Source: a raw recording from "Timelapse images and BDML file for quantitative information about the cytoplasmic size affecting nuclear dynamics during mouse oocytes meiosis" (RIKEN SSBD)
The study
The authors follow live mouse oocytes with normal, experimentally halved or doubled cytoplasm through meiosis I by 3D confocal time-lapse, to test how cytoplasm size affects the acentrosomal spindle and chromosome alignment.

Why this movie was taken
It is one recording from a kinetochore-tracking set used to study misaligned chromosomes; this does not say what this oocyte shows. Its cytoplasm size is not recorded. Magenta: chromosomes (H2B-mCherry). Green: kinetochores (2mNeonGreen-CENP-C). The spindle is unlabelled and may be seen side-on, tilted or end-on. Single panel, 30 µm field around the chromosomes, smaller than the cell; 0.119 µm per pixel. 61 frames, listed as 3 min apart, 0 to 180 min from the first frame shown; no printed clock. Time of nuclear envelope breakdown is unknown, and only part of meiosis I may be covered. Each frame is a maximum projection of 17 planes 1 µm apart, lightly smoothed, with fixed contrast per channel, so depth is lost. Frame order was reversed because companion series are numbered backwards; the direction of time is not confirmed for this movie. Whole-field shifts may be microscope re-centring.

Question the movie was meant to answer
How are the chromosomes and their kinetochores arranged, and does any chromosome's position relative to the others change over the recording?

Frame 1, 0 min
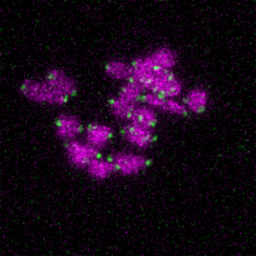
This is the chromosome set of a mouse oocyte in meiosis I. Normally, 20 bivalents, each a pair of homologous chromosomes held together by crossovers and cohesin, must be aligned before the homologues separate. Each homologue's two sister kinetochores usually act as one unit, so a bivalent offers two attachment sites facing opposite ways. Mouse oocytes lack centrosomes; in other work, many microtubule-organizing centres assemble a barrel-shaped spindle, and motors and kinetochore attachments gradually bring bivalents to its equator. The study asks how cytoplasm size affects this; here, tracking CENP-C kinetochores against H2B chromosomes can show whether any bivalent stays away from the rest.

At this point the bivalents are condensed but not gathered into a plate. They spread over roughly 22 by 16 µm, in a crowded group, a loose arc below it, and outlying chromosomes on both flanks. Several bodies, including those in the arc, carry CENP-C spots at opposite ends, as expected of intact bivalents, although their axes point in different directions. This fits prometaphase, before stable bi-orientation is general. A tilted or end-on spindle could exaggerate the scatter in projection, so neither attachment nor true misalignment can be judged yet, and overlap prevents a reliable count.

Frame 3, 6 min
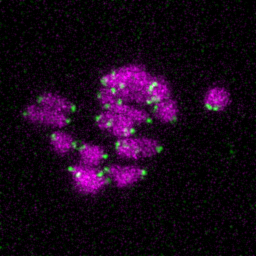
The bivalents are lining up their axes, while one chromosome separates from the group. In the central group, CENP-C spots now sit mainly along its two flanks, and most bivalents below it point the same way, unlike the mixed orientations at 0 min. This probably reflects kinetochores engaging a common spindle axis and starting to bi-orient. The long body below the central group is brighter at one end and carries extra CENP-C spots there, so it may be two overlapping bivalents, and its widely spaced end kinetochores are not good evidence of tension.

At 3 min a round chromosome body appears just beyond the crowded group, and by 6 min it lies about 3 µm clear of it. Its two CENP-C spots sit side by side, facing the group, so both kinetochores may be pulled or oriented toward the same pole; a tilted bivalent is also possible. It may not be the flank chromosome seen at 0 min, because another body remains near that position at 3 min. If time runs backward, this would instead be a chromosome joining the group.

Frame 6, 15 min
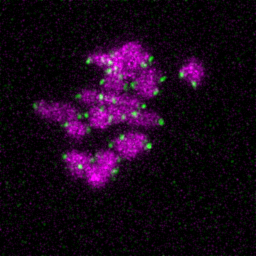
The bivalents are congressing into a broad, loose plate. Apart from the outlier, the set narrows along the shared kinetochore axis from about 18 to 15 µm and lengthens slightly across it. The gap to the flank pair closes: one of these bivalents appears to merge into the central group by 12 min, while the other stays at the edge, elongated, with CENP-C at both ends. Below the central group, two bivalents that overlapped at 6 min can be told apart at 9 min. Most bivalents keep kinetochores facing opposite ways, which suggests that bi-oriented pulling and chromosome-arm forces are centring them, although spindle rotation could contribute.

The outlier remains detached but approaches between 9 and 12 min, its gap falling from about 4 to 2 µm, then stalls. It lies along the apparent spindle axis, so it is probably near or beyond a pole. Both kinetochores still face the group but are farther apart, so bi-orientation is not evident.

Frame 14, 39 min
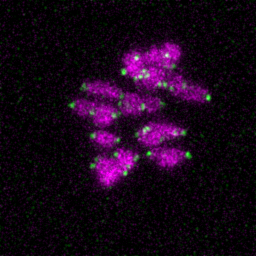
The outlier reaches the other bivalents, so its wide separation was temporary. It still sits about 2 µm away at 18 min, touches the upper cluster by 24 min, and overlaps its edge by 33 min. A round body of similar size stays recognizable on that edge at 36-39 min, so the outlier has probably joined the group without centring in it. This could be partial congression from near a pole, perhaps by kinetochore-motor transport or capture by the far pole. Overlap obscures its kinetochores, so bi-orientation remains unproven.

The elongated flank bivalent stays peripheral to 24 min, then moves in beside its neighbours by 30 min. By 39 min most resolvable bivalents lie nearly parallel with CENP-C at opposite ends, as expected of bi-orientation; one small bivalent's kinetochores are about 3 µm apart.

Alignment is still incomplete. The bivalents form two staggered rows about 16 µm wide overall, and an elongated body now projects from the upper cluster, its CENP-C leading poleward. It carries more than two CENP-C spots, so it may be overlapping bivalents and not one stretched one. The rows are not segregating homologues, because bivalents in each retain kinetochores at both ends. Individual bivalents probably still oscillate along the spindle, although tilt may exaggerate the stagger.

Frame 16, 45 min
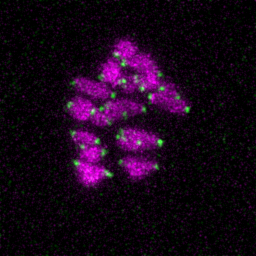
The bivalents tighten along the shared kinetochore axis, but not yet into a single plate. Their spread falls steadily from about 17 to 14.5 µm, mainly because the bivalents farthest poleward on one flank shift inward relative to the rest, forming a straighter row. The offset second row persists, so congression is probably continuing while balanced pulling remains incomplete; spindle rotation could also contribute.

At the lower edge, overlapping bivalents separate by 42 min into a stack with CENP-C toward opposite poles, strengthening the evidence for bi-orientation. The projecting body still leads poleward but by 45 min appears less drawn out. It carries several CENP-C spots along its length, the outermost about 4.5 µm apart, so at least two bivalents probably overlap there.

A round chromosome body now bulges from the upper end, moving out about 1.5 µm, mostly after 42 min. It has nearly the size of the early outlier and a similar share of the H2B signal, about 6%, so it is probably the same chromosome leaving the edge it joined. Two CENP-C spots again lie near its group-facing side, but overlap prevents its attachment state from being established.

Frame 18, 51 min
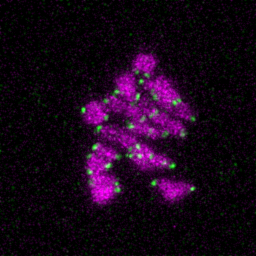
The plate keeps reorganizing, and one bivalent now moves poleward out of it. The lowest bivalent shifts about 2.5 to 3 µm away from the stack opposite it, nearly all between 48 and 51 min, opening a wide gap. It keeps one CENP-C spot at each end, still about 4 to 4.5 µm apart, so it probably stays bi-oriented and under tension while the pull toward one pole temporarily wins. Spindle rotation may contribute, because many kinetochore axes now tilt the same way.

In the middle, the staggered rows blend into a more continuous oblique band, but overlap hides whether those bivalents have centred.

The round chromosome at the upper end stays outside the group, joined by a narrow neck. Two CENP-C spots remain side by side facing the group, so its bi-orientation is still doubtful.

The projecting body broadens and shows two poleward CENP-C spots at 48 min, as expected if two bivalents overlap there.

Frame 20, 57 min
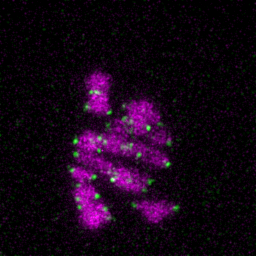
Alignment loosens at the upper end: the round chromosome and its neighbour break away together toward one pole. Relative to the lowest bivalent, the round body shifts about 3.5 µm and the neighbour about 1.5 µm, mostly after 54 min, leaving roughly 2 µm gaps to the bivalents beside and below them. Their shared movement suggests a poleward pull, though spindle rotation could contribute. The neighbour carries CENP-C on opposite sides, about 2.5 µm apart, compatible with bi-orientation. The round body's paired spots still lie side by side, now at the junction between the two, so its attachment remains uncertain.

Elsewhere centring continues. A formerly protruding flank bivalent moves in about 1 µm and joins the rows. The lowest bivalent recovers part of its excursion: its gap to the opposite stack falls from about 4 to 2.5 µm by 54 min, then changes little. Its end kinetochores stay nearly 5 µm apart, supporting oscillation under tension rather than loss of attachment. The group therefore still resembles prometaphase.

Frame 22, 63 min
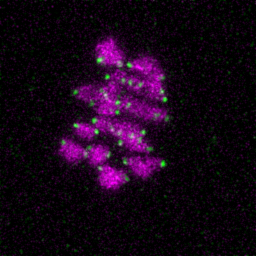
The bivalents congress again, reversing both poleward excursions. The lowest bivalent and the bottom one of the opposite stack close from about 7 to 4 µm centre to centre, mostly by 60 min, leaving a narrow gap. Each keeps CENP-C at opposite ends, about 4.4 and 3.4 µm apart, so they probably re-centre while bi-oriented.

The two upper outliers separate into side-by-side bodies at 60 min, each with candidate kinetochores on opposite sides, 2 to 3 µm apart. This weakens the earlier suspicion that both kinetochores of the round one face a single pole; a tilted, later reoriented bivalent fits better. By 63 min only one body is distinct there, close to the main group. Its position and kinetochore spacing match the neighbour, and its H2B signal is larger than that of either body alone at 60 min, so the smaller round chromosome probably lies partly behind the neighbour or has rejoined the group.

Alignment remains incomplete. The opposite stack resolves into four bivalents, two lying end to end along the spindle axis, so one sits poleward of the other. Spindle rotation may contribute to these rearrangements.

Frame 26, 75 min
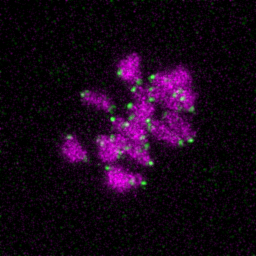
Alignment loosens again, so the congression at 63 min was only partial. Two bivalents on the same poleward flank leave the main group. One detaches by 66 min and stays out, with CENP-C at both ends, nearly 4 µm apart. The other, previously end to end with a neighbour, drifts from about 3 to 4 µm from it centre to centre, leaving a clear gap by 72 min; its end kinetochores are about 3 µm apart. Both therefore look bi-oriented but off-centre, probably because poleward pulling and arm-directed forces are not yet balanced.

By 72 min, bivalents on the opposite flank also stand apart from the central column, so the set is staggered on both sides. This is not homologue separation, because the resolved bivalents keep kinetochores at both ends. Between 72 and 75 min the whole set also turns by roughly 6 to 10°, with its widely separated members about 12 µm apart throughout, so the spindle probably rotates with them; any tilt would exaggerate the stagger.

The two lowest bivalents keep converging and overlap from 69 min, though they may lie at different depths. The chromosome left at the upper end, round and with the larger H2B signal of the former pair, remains peripheral.

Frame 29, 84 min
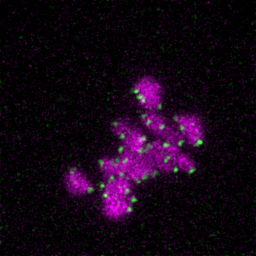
The bivalents congress again, now into a more compact oblique band. Apart from one remaining outlier, their spread along the shared kinetochore axis falls from about 14 to 11.5 µm, while the band's length stays near 17 µm.

The elongated bivalent off the poleward flank moves back first: its inner kinetochore meets the central group at 78 min, and its body overlaps it by 81 min. Opposite-flank bivalents also close much of the gap to the central column. Convergence from both sides fits balanced pulling by bi-oriented kinetochores plus arm-directed forces, though spindle rotation could contribute.

The other poleward bivalent does not recover. It stays about 1.3 µm clear of the group, with end kinetochores still about 3 µm apart, so it looks off-centre rather than detached.

The upper round chromosome also remains peripheral. By 84 min several CENP-C spots lie on one side and a fainter one opposite, about 2.5 µm away, compatible with bi-orientation unless some belong to a neighbour. One opposite-flank bivalent stands apart at 84 min, so alignment is still incomplete.

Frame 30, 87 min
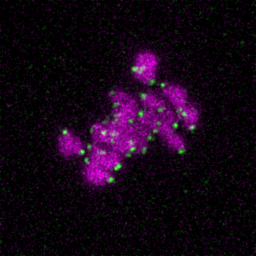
The whole bivalent set turns together, so the main event is rotation and not a new round of congression. After allowing for the field shift, bivalents on opposite sides move in opposite directions, and the two lowest kinetochore axes tilt the same way, which fits a turn of roughly 7 to 10°. The unlabelled spindle probably turns and carries its attached bivalents, although slight turning of the oocyte would look the same.

Alignment loosens on the opposite flank. The elongated body there resolves into two apparent bivalents nearly end to end, and another now projects from the central rows with CENP-C leading poleward. Tilt may have exposed both.

The poleward outlier stays out, its end kinetochores still about 3 µm apart, though its gap to the group narrows slightly.

The round chromosome now has a clear gap below it, with CENP-C on opposite sides roughly 2 to 2.5 µm apart. This strengthens the case for bi-orientation, yet it remains uncentred.

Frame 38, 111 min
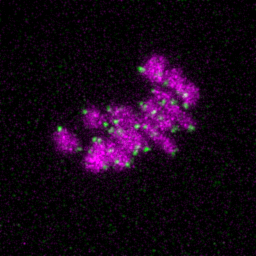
The bivalent set continues its turn while single bivalents make excursions. From 87 to 93 min it turns about another 11° the same way, its widely separated members still about 13 to 13.5 µm apart, then changes direction little, so the spindle probably keeps rotating and settles. Alignment makes no net progress: the set still covers about 12 µm along the kinetochore axis and 16 to 17 µm across it.

The clearest excursion is on the opposite flank, where the projecting bivalent moves poleward out of the group, lies free as a thin rod at 96-99 min with CENP-C at each end about 4 µm apart, then returns and overlaps its neighbours by 111 min. This fits a bi-oriented bivalent oscillating under tension. A rigid turn would not change its distance from its neighbours, so in-plane rotation alone cannot explain it, though roll remains possible.

A cleft opens across the group around 96-99 min and fills again by 108 min. The poleward outlier touches the lowest bivalents for part of this time but stays uncentred, its end kinetochores about 3.3 µm apart. Near it, another bivalent edges out along the same flank, with kinetochores about 3 µm apart.

The round chromosome meets its elongated neighbour, forming a row along the apparent spindle axis. Both have candidate kinetochores at opposite ends, so they are probably bi-oriented but staggered.

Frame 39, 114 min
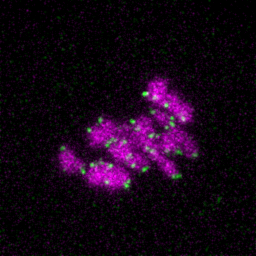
The bivalents rearrange again without net congression: the set still spans about 12 to 12.5 µm along the kinetochore axis and 16 µm across it. The whole set shifts about 2.5 µm in near-unison, which says little about spindle forces because re-centring could cause it.

Within the group, overlapping bivalents open into more distinct parallel rods. A cleft now separates the lowest pair from the central column, and a small bivalent stands apart below the upper row, with candidate kinetochores about 2.7 µm apart. Because CENP-C still lies at opposite ends of most resolvable bodies, this is probably bi-oriented bivalents sliding past one another, or a slight roll of the spindle that exposes them, rather than homologue separation.

The poleward outlier stays uncentred, its end kinetochores about 3.5 µm apart, though its inner one now nearly touches the lowest pair. Next to the flank bivalent above it, another CENP-C spot appears at the poleward edge, so a neighbour has probably moved outward. The round chromosome remains peripheral beside its elongated partner.

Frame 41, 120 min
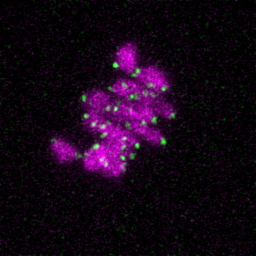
The whole bivalent set turns again, by about 15° over 6 min and at a fairly even rate. The line from the poleward outlier to the round chromosome keeps its length, near 13 µm, while its direction changes, and the outlier's kinetochore axis and the thin opposite-flank rod turn by similar amounts. The unlabelled spindle probably rotates with its attached bivalents, although oocyte turning would look the same; re-centring could explain the accompanying shift.

Alignment makes no net progress: measured along the turned axis, the set still covers about 12 by 16 µm. Locally, the cleft above the lowest pair closes by 117 min, so those bivalents have moved together or now overlap in depth. The round chromosome instead moves about 1 µm farther from its elongated partner, with candidate kinetochores on opposite sides, about 2.4 µm apart, though the inner one may be the partner's. The outlier stays separate, its kinetochores still about 3.5 µm apart, consistent with bi-orientation away from the centre.

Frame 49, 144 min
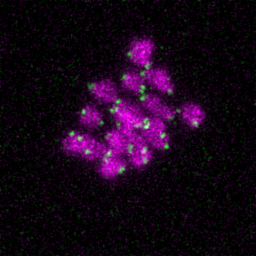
The bivalents still exchange positions without net alignment, and a new outlier forms on the opposite flank. A body beside the upper elongated bivalent emerges from overlap by 135 min, stays touching it at 141 min, then separates between 141 and 144 min as their centres go from about 3 to 5.5 µm apart. Candidate CENP-C spots lie about 2.5 µm apart on opposite sides of it, so it may be bi-oriented and pulled poleward, though the inner spot could belong to a neighbour.

The thin rod makes another excursion, standing clear at 132-135 min with end kinetochores about 4 µm apart, then rejoining by 141 min. Its length and share of the H2B signal, about 5%, resemble those at 96-99 min, so it is probably the same bivalent, and its repeated return supports oscillation under tension. The whole set also rocks, turning about 8° at 129-132 min and back by 138 min.

The long-standing poleward outlier now overlaps a neighbour end to end, but remains off-centre. Two upper bivalents on its flank pull clear of the central column, and the round chromosome stays peripheral, its kinetochores about 2.6 µm apart. The set spans about 13 by 16 µm; clearer gaps between bodies reflect loosening or spindle roll, not homologue separation, because most resolvable bivalents keep CENP-C at both ends.

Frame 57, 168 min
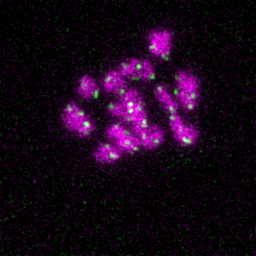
The bivalents regroup, turn together and then reorganize abruptly, probably because the spindle first rotates and then rolls or tilts. The opposite-flank outlier returns first: it approaches by 147 min and overlaps its neighbours by 153 min, so its poleward excursion was temporary. From 147 to 153 min the set turns about 11 to 15° in the plane of view, while the poleward-flank body and the round chromosome stay about 12.5 µm apart.

Between 156 and 159 min, a cleft opens between the central column and the opposite-flank bivalents, and it persists. It runs roughly along the kinetochore axes, which argues against homologue separation. A rod and a thicker bivalent there lie nearly end to end, each with CENP-C at both ends, about 2.7 and 3.1 µm apart, so they look bi-oriented but staggered.

By 168 min, many bivalents form a broken ring around the central ones. In mouse oocytes chromosomes gather at the rim of the future spindle equator as a prometaphase belt [PMC12457643], so this may be a more tilted view, though not fully end-on, because kinetochore pairs are still spread in the plane. The round chromosome's kinetochore separation falls from about 2.5 to 1.9 µm, compatible with tilt or lower tension. It stays peripheral, and the poleward-flank bivalents separate again, so alignment remains incomplete.

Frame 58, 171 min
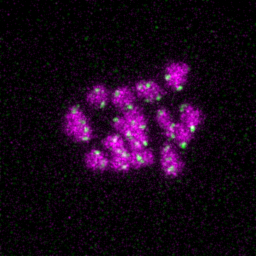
The whole bivalent set turns again, by about 16° in 3 min, roughly twice the rate of the turn before 120 min. Lines joining widely separated bivalents rotate by nearly equal amounts while their lengths hardly change: the poleward-flank body and the round chromosome stay about 13 µm apart. Several kinetochore axes turn the same way. The spindle probably rotates as a unit with its bivalents attached, although oocyte turning would look the same and re-centring may explain the accompanying 2 µm shift.

Alignment does not improve. The broken ring and the cleft beside the central column persist, and the round chromosome stays outside, its kinetochores still about 1.8 µm apart.

Locally, the elongated body nearest the round chromosome on the opposite flank resolves into two overlapping bivalents, each with candidate kinetochores about 2.7 µm apart, so both may be bi-oriented. One now touches the rod. This probably reflects sliding or slight roll rather than homologue separation.

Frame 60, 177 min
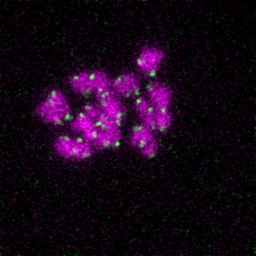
The bivalents stop turning together and return to local regrouping without net alignment. The line from the poleward-flank body to the round chromosome keeps its direction and its length, near 13 µm, so the common 3 to 3.5 µm shift is probably drift or re-centring.

Two upper bivalents converge and blend by 177 min. Below them, two of the lowest bivalents overlap by 174 min and then, as a pair, show a narrow gap from the central column. Across the persistent cleft, two overlapping opposite-flank bodies appear to slide into an end-to-end stagger, while the rod's candidate end kinetochores lie about 3.5 µm apart, compatible with tension. Unequal pulling on bi-oriented bivalents could produce this, although spindle roll remains possible.

The poleward-flank body broadens, and its CENP-C spots suggest two nearly parallel pairs. It holds about 10% of the H2B signal, against 6 to 7% in the flank bivalent before 130 min, so it probably contains two overlapping bivalents. The round chromosome remains outside, its kinetochores about 2.1 µm apart. Homologue separation is not evident.

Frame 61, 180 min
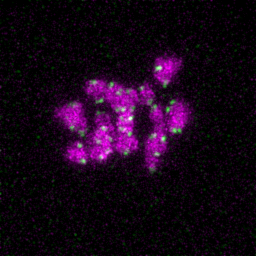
The kinetochore axes turn while the bivalent set as a whole does not. Several resolvable axes swing about 10 to 25° in the same sense, yet the line from the flank body to the round chromosome keeps its direction and its length, near 12.5 µm. This fits a roll or tilt of the spindle, or bivalents reorienting individually, better than another in-plane rotation.

The central bivalents open into two columns along these axes, and one of the lowest pair separates, its kinetochores about 1.9 µm apart. On the opposite flank, the stagger collapses into a compact body with two CENP-C spots at each end, either overlapping bivalents or resolved sister kinetochores.

The "poleward-flank" body now lies mainly beside the group, so that label no longer shows that it is near a pole.

The recording ends without a stable plate or homologue separation. Bivalents repeatedly change places, and the round chromosome remains the clearest outlier, its candidate kinetochores still on opposite sides.

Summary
In mouse oocyte meiosis I, each bivalent must attach its two homologous kinetochore units to opposite poles of an acentrosomal spindle. Poleward pulling and chromosome-arm forces then centre it. Here the bivalents begin scattered and differently oriented (0 min), then gain largely parallel axes with CENP-C at opposite ends (6-39 min), probably as they bi-orient. One early outlier approaches from 9 min and joins the edge of the group by 24-33 min; it probably leaves again at 45-57 min. The set tightens at 39-45, 57-63 and 75-84 min, but individual bivalents repeatedly move out, including the lowest at 48-51 min and a thin rod at 96-99 and 132-135 min; both return. This fits oscillation of bi-oriented bivalents under unequal forces. The set turns together in several bouts, most clearly at 84-93, 114-120, 147-153 and 168-171 min, probably with its spindle. After 156 min a cleft and broken ring suggest roll or tilt. The recording ends without a stable plate or recognizable homologue separation. This account assumes the unconfirmed forward time order.

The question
The movie answers this partly. Most resolvable bivalents develop similarly directed axes with kinetochores at opposite ends, but remain staggered (compare 0, 51 and 144 min). Positions clearly change: the early outlier joins the group's edge (6-33 min), the lowest bivalent moves out and back (48-63 min), and an opposite-flank bivalent separates by 144 min and rejoins by 153 min. Two different chromosomes probably take turns as the upper outlier. The early outlier and the round body at 45-60 min each hold about 5-6% of the H2B signal and are probably the same bivalent. The round chromosome that stays peripheral from 63 to 180 min holds about 8%, like that body's neighbour at 51-60 min, so it is probably the neighbour. Persistent misalignment along the spindle is not established, because the spindle is unlabelled, projection removes depth, and overlap prevents counting all bivalents. Attachment is inferred, not seen.

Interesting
1. The bivalent set turns in bouts, by about 17° at 84-93 min, 15° the opposite way at 114-120 min, then back by 11-15° at 147-153 min and 16° at 168-171 min. The spindle may be turned to and fro by cytoplasmic or cortical forces. The common turn is fairly certain, its cause is not. Label microtubules and cortex, track in 3D, and perturb actin.

2. The thin rod leaves and returns twice, with kinetochores about 4 µm apart each time it stands clear and a similar H2B content. Bi-orientation may therefore survive large excursions. Confidence is moderate, because overlap interrupts tracking. Follow it in 3D with labelled microtubules, and test cold-stable attachments.

3. The late round chromosome's kinetochores lie only about 1.8-2.6 µm apart from 114 min, against roughly 3-4 µm in several rods, although its H2B signal suggests one of the larger chromosomes. It may have lower tension, a different crossover arrangement or simply more tilt; in other work, chromosomes in the outer region of the spindle equator stretch later than inner ones [PMC12457643]. Confidence is low. Measure 3D distances, label MLH1 in fixed pachytene oocytes to learn which chromosomes have such crossovers, and identify this chromosome by FISH after imaging.

